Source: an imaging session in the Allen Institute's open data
# When this mouse ran, area AL signalled motion that went against the background

A running animal sees the whole scene slide past. Anything that moves against that flow is probably a separate thing, and worth noticing. In this mouse, one area of visual cortex registered such conflicts, and did so only during running. In the anterolateral area (AL), excitatory cells that responded to a wide field of moving dots were 42% more active when a small group of dots moved against the field than when it moved roughly with or across it. When the mouse stood still, the difference vanished.

Primary visual cortex (V1), recorded at the same moments, behaved differently. Running nearly doubled its activity, yet its overall output was indifferent to the conflict. Running therefore changed how strongly V1 responded and what AL responded to. The mouse was no passive viewer either: when running, it nearly always braked as the field appeared, then sped up or stayed slow according to the direction of flow.

## The circuit and the experiment

V1 receives the retinal image through the thalamus and passes it to a ring of smaller areas. Three of them, AL, the rostrolateral area (RL) and the anteromedial area (AM), belong to a stream associated with motion and the guidance of action. They also receive input from the pulvinar, a thalamic nucleus that combines signals from cortex and from the superior colliculus in the midbrain.

A six-month-old male mouse stood head-fixed on a running disc beside a screen, with no task and no reward. Its excitatory neurons carried the calcium indicator GCaMP6f. All four areas were imaged together, 9.5 times a second, at about 120 and 225 micrometres deep, in layer 2/3. Of 471 cell bodies, 391 gave clear calcium transients: 134 in V1, 101 in AL, 123 in RL and 33 in AM. "Activity" below means firing inferred from those transients.

After receptive-field mapping, gratings, and two minutes each of grey and black screen, the mouse saw 2,024 one-second displays of moving dots, separated by half a second of black. A display held a small central patch alone (396 trials), a wide field alone (396), or both, moving 45° to 180° apart (1,232). The patch was about an eighth as wide as the field. On nearly all trials, either 100% or 60% of the dots shared a direction. The mouse ran for 24% of this period, and its running had no effect on the dots.

The V1 and AL cells looked at places about 20° from the centre of the patch, and the RL and AM cells about 40° from it. For most cells the patch was thus at the edge of or outside the receptive field, the part of the scene that drives a cell directly.

## 1. AL responds to motion conflict during running

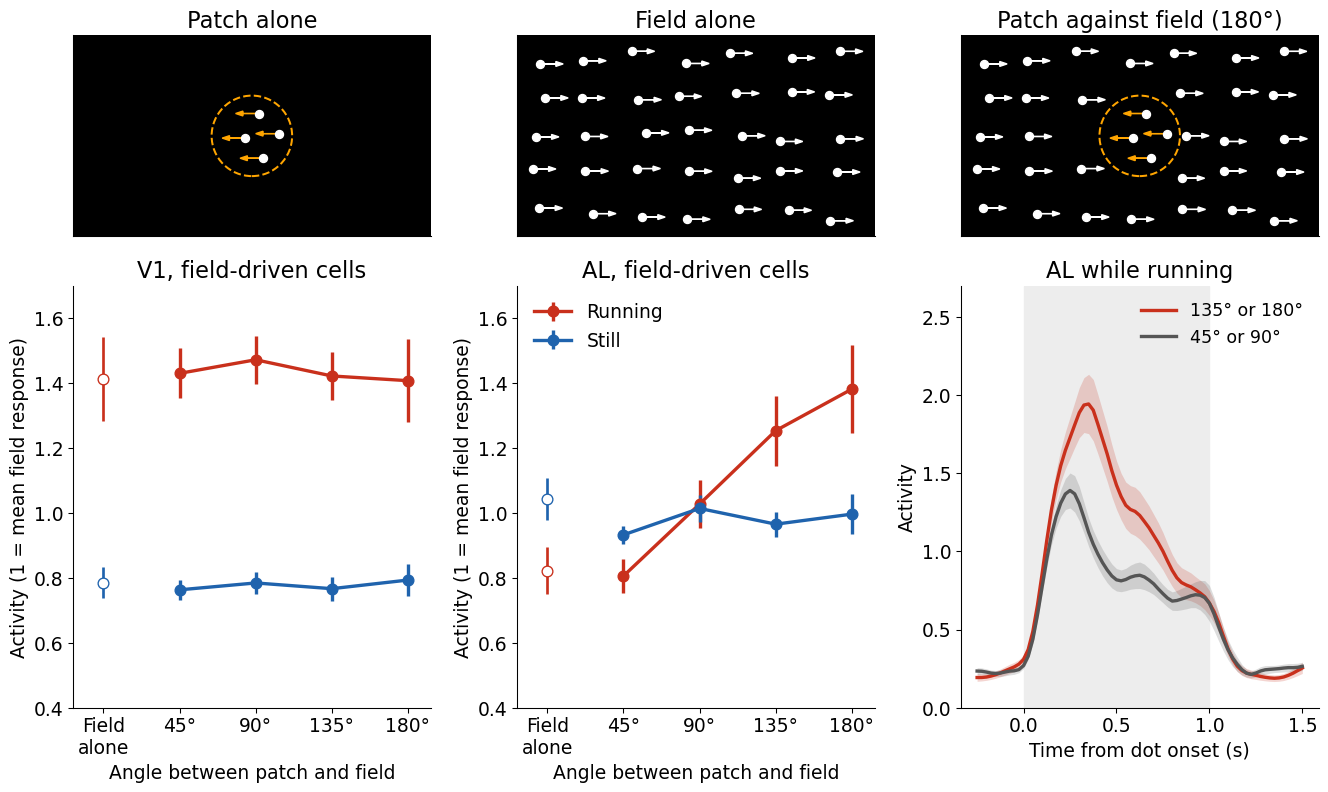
The top row sketches the three displays, not to scale. Below, activity is plotted against the angle between patch and field; bars and bands in all figures are standard errors across trials or running starts.

During running, the 62 AL cells driven by the field grew steadily more active as the angle widened. Relative to their average field response, they gave 0.80 at 45°, 1.01 at 90°, 1.26 at 135° and 1.38 at 180°. The two wide angles beat the two narrow ones by 42% (95% interval 22 to 66%; 318 trials), a gap that shuffled trials matched less than once in a thousand. It remained after allowing for simple likings for one patch or field direction. Nor was it special to front-to-back flow, the kind that running normally produces. In the still mouse the gap was −3% (721 trials). In V1 it was absent in both states, and RL and AM showed no reliable effect.

The preference was widespread but uneven. About two-thirds of the 62 cells leaned towards conflict. On trials not used to rank them, the gap was about 70% in the ten strongest and 30% in the rest. Across all 101 AL cells, driven or not, it was about 25%. It appeared at both depths, and in the mesh of axons and dendrites around the AL cells, but not in the mesh in V1. It was 57% when all the dots moved together and 29% when only 60% did, although that difference could be chance. It peaked about 0.4 seconds after the dots appeared, just after the ordinary onset response, and had faded by one second.

Running speed, pupil size and gaze position did not account for it, and a wide pupil in a still mouse did not bring it out. Two things call for caution. The dependence on running was not predicted beforehand, and the effect fell from about 50% in the earlier running trials to 27% in the later ones, where it was only marginal.

Other work suggests a source. Excitatory cells in the superficial superior colliculus respond more and more as the surround's direction departs from the centre's (Barchini et al., 2018). Pulvinar axons bring higher visual areas signals about both the stimulus and its locomotor context, distinct from those that V1 sends (Blot et al., 2021). My guess is that running opens this route into AL. Alternatively, AL may compute the conflict itself, through inhibition between cells with like direction preferences that takes hold only during running. Neither input was recorded here.

## 2. V1 holds the two directions from which a conflict could be computed

The field drove 72% of cells in V1, 61% in AL, 48% in RL and 30% in AM. Its direction mattered to 58%, 47%, 21% and 21% respectively. Firing was sparse: the typical driven cell gave a clear transient on only 7% of field trials. Together, though, the cells identified which of four directions the field took on 92% of held-out trials, where chance is 25%. The mouse's eye and running movements alone gave 35%.

Cell for cell, AL knew the field's direction about as well as V1 did. It knew far less about the patch. With the field present, V1 identified which of four directions the patch took on 53% of trials, AL on 31%, and RL and AM at chance. Twenty-one V1 cells were sensitive to the direction of the embedded patch, and 19 of them were also tuned to the field. Only three AL cells were sensitive to it. AL also tended to depend more on the dots agreeing. When agreement fell from 100% to 60%, tuned V1 cells kept 91% of their preferred response and AL cells kept 66%, though cells of the two areas overlapped widely.

This fits AL pooling many local V1 signals, losing detail about the patch while gaining sensitivity to overall flow. Coherent motion is known to drive AL more than V1, but also to favour the lower visual field (Sit and Goard, 2020), and these AL cells looked lower than the V1 cells did.

Timing gave little sign of a relay from area to area. The median cell reached half its peak at 0.17 seconds in V1 and 0.21 in AL and RL, a difference smaller than one imaging frame. Within V1, the early and late cells ranged from under 0.1 to about 0.3 seconds, and they largely kept their order across separate sets of trials. A few cells stood out from the sparse majority. One in V1 and two in AM fired a burst at 80% or more of field onsets and on almost no lone-patch trials, as if reporting that the whole scene had lit up.

## 3. Running amplifies V1 and reshuffles the higher areas

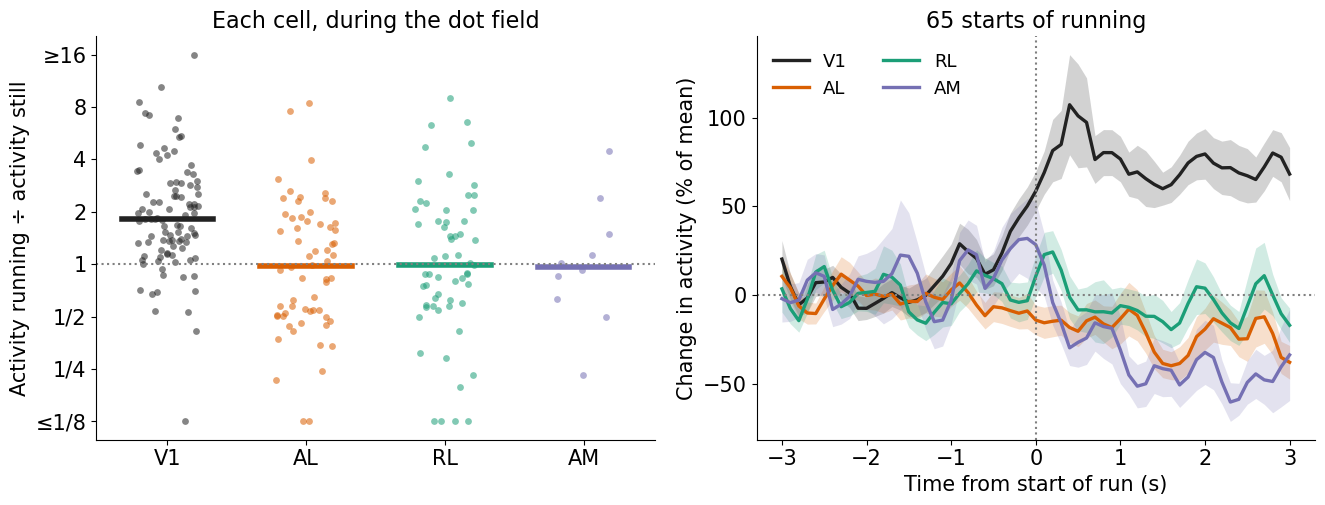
Running raised the activity of the median field-driven V1 cell 1.8-fold. Of 96 such cells, 53 rose reliably and four fell. The gain was 2.4-fold in the upper plane and 1.5-fold in the deeper one. It followed movement more closely than it followed the pupil: in the still mouse, V1 responded no more when the pupil was wide than when it was narrow.

In AL and RL the median cell did not change (0.97-fold and 0.99-fold), but that average hides a turnover. In AL, 19 cells rose and 23 fell. In RL, 17 rose and 12 fell. Activity in the gaps between displays roughly doubled in V1 during running. It dropped to 61% of its still level in AL and 72% in RL, so responses there stood out more against their background. Despite all this change, the whole population identified field direction equally well in the two states, at 92%.

V1 began to rise before the mouse set off. Across 65 starts, its activity was up 33% in the last half-second before forward movement, while AL and AM dipped once the run was under way. Much of that lead may reflect the mouse shifting its feet. In the 24 starts with no earlier jiggle of the disc, the rise was 21% and not reliable. The session does not establish a signal that precedes all movement.

Larger surveys also find that running raises V1 activity and can lower it in anterior visual areas (Christensen and Pillow, 2022). One proposed cause in V1 is that running recruits VIP interneurons, which inhibit other inhibitory cells (Fu et al., 2014), although that account is incomplete during visual stimulation (Pakan et al., 2016). AL did not share V1's gain. It may have its own state-dependent inhibition, or draw on V1 cells other than these.

## 4. The field suppresses cells that prefer a lone patch, and leaves V1 and AL less sensitive

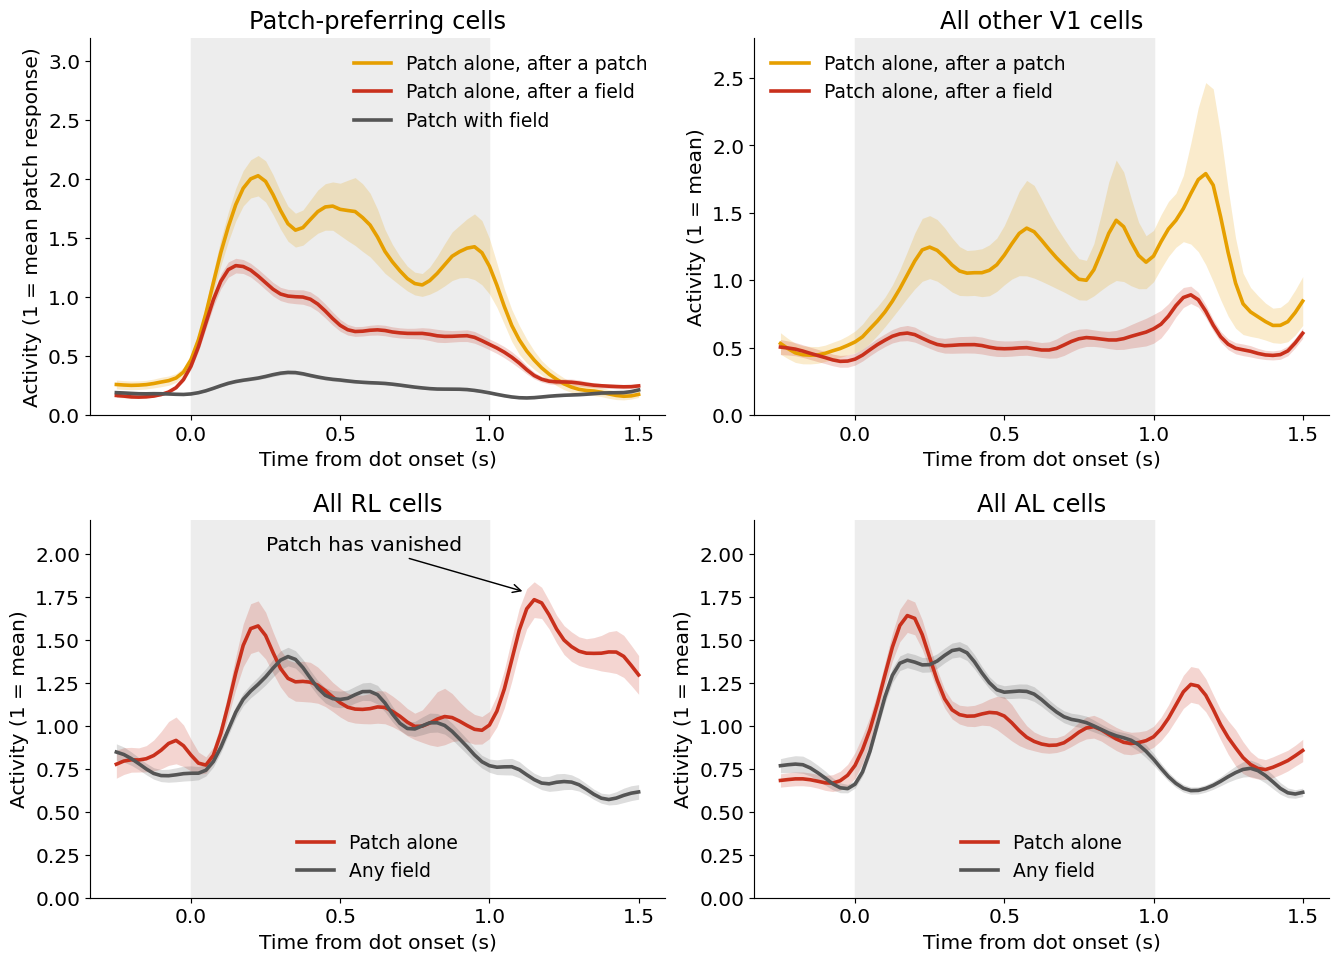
Thirty-eight cells, about one in ten, responded to the lone patch and preferred it to displays with a field (top left). There were 12 in V1, 13 in AL, 11 in RL and two in AM. Adding the field cut the typical such cell to about a sixth of its activity, on trials not used to pick it. A field moving opposite to the patch suppressed them about as much as any other. Only two of the 38 cared which way the patch moved. These cells reported a small thing in an otherwise empty scene, which is a different job from reporting motion conflict.

The field's influence outlasted it. The cells responded nearly twice as strongly to a patch that followed another patch as to one that followed a field, even though half a second of black lay between displays. The effect held in the still mouse, and it was not peculiar to these cells. The ratio was 2.1 in the rest of V1 (top right) and 1.7 in the rest of AL, though only 1.2, and unreliable, in the rest of RL. Responses to the field itself changed much less, but even these began 38% larger in V1 after a patch than after a field.

The likely mechanism for the immediate effect is surround suppression. In V1, wide stimuli recruit somatostatin interneurons through horizontal axons, and these inhibit excitatory cells (Adesnik et al., 2012). The lingering part looks like general adaptation to a strong stimulus, and it could begin in the eye. The field was much brighter than the patch, and the pupil was about 48% wider after a patch than after a field. Differences in pupil size from trial to trial did not explain the effect, but the retina may still have been recovering from the light.

## 5. RL marks the disappearance of the patch

When the lone patch vanished, RL fired again, about as strongly as when it had appeared (bottom left above). In the period 0.1 to 0.4 seconds after the patch ended, RL activity was about 50% higher than during the patch's last moments. After a field ended, it fell by about a third. AL gave only a smaller, briefer bump (bottom right).

Seventeen of the 123 RL cells responded specifically to the end of the patch, against six of the 268 cells in the other three areas. They lay at both depths, and the median one reached half its peak about 0.17 seconds after the dots disappeared. None of them was reliably excited by the patch itself, so different cells marked its arrival and its departure. RL's late response was just as clear in the still mouse.

This is odd for two reasons. These RL cells looked at a region far from the patch, and the field, whose ending removed far more light, drew no such population response. One guess is that the patch falls in their inhibitory surround, so that its removal releases a rebound. A field would supply excitation as well as inhibition and leave less to rebound from. Another guess is that RL receives a wide-ranging "object gone" signal from the colliculus by way of the pulvinar. Because the next display always came half a second later, some contribution from expectation cannot be excluded.

## 6. The field first brakes the mouse, then sets its pace

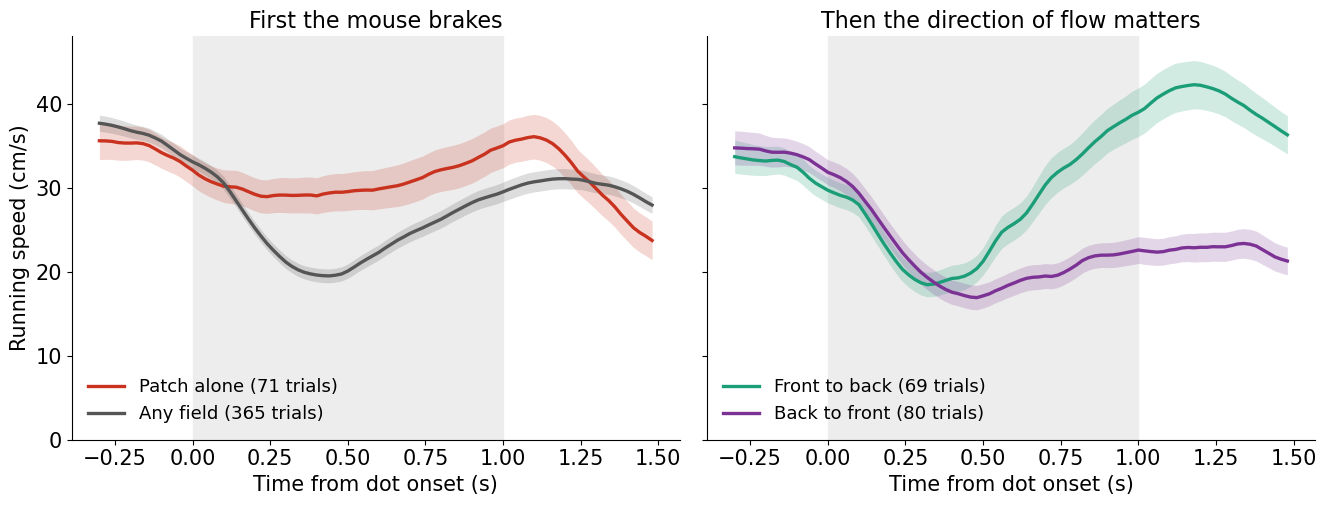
When the field appeared during a run, the mouse slowed on 90% of 365 occasions, on average from 34 to 21 centimetres per second. With the lone patch it slowed only from 33 to 29. The two speed traces parted within about 0.15 seconds. The brake persisted over 50 minutes: the mouse lost 34% of its speed in the first quarter and 44% in the last. Every direction of flow triggered it.

From about half a second, direction took over. Under front-to-back flow, the kind that forward running produces, the mouse recovered and overshot, reaching 40 centimetres per second by the end of the display. Under back-to-front flow it stayed near 22. Vertical flow gave speeds in between, 34 for downward and 24 for upward. The effect of direction appeared in both halves of the session. It acted on runs already under way and did not launch new ones: a resting mouse set off on 5% of trials or fewer, whichever way the field moved.

The mouse also slowed when a lone patch vanished, from 36 to 24 centimetres per second, against 31 to 29 when a field vanished. That parallels RL's response, though nothing here shows that RL caused it.

The two phases probably reflect two circuits. A sudden light is known to halt running mice through the superior colliculus, with help from V1 (Liang et al., 2015), and the early brake resembles that reflex. The size of the early cortical response in each of the four areas did not predict how hard the mouse braked (all correlations about 0.1 or weaker). The later phase may be a reflex to optic flow. With a screen on one side only, an attempt to turn with the flow could also register on the disc as a change of speed.

## 7. Without a stimulus, cells keep their partners, but not by tuning

Pairs of cells in the same imaging plane that fluctuated together from one dot trial to the next also tended to be active together on the blank screens. The match was weak but above shuffles in V1, AL and RL, with a correlation across about 8,000 pairs of 0.10 on grey and 0.12 on black. Sharing a stimulus preference predicted almost nothing (0.03 or less). Spontaneous activity thus resembled the variable part of the evoked response more than the pattern set by the stimulus. Shared inputs related to the animal's state are the likely cause, although two minutes of sparse firing could hide weak groups of similarly tuned cells.

Darkness did not quiet V1. It was twice as active on black as on grey, while AM's activity halved. The mouse also began moving at about the time the screen went black, so light and behaviour cannot be separated here.

## How far this reaches

These are observations from one session in one mouse, with no circuit manipulated. Each area viewed a different part of the screen, so differences between areas are partly differences in what their cells saw. In particular, V1 cells centred on the patch might show a conflict signal that these did not. AM contributed too few cells for firm conclusions.

Within those limits, the session offers a specific prediction. If the pulvinar supplies AL's conflict signal, silencing it should flatten AL's dependence on the angle between patch and field during running, while sparing the two directions held in V1.

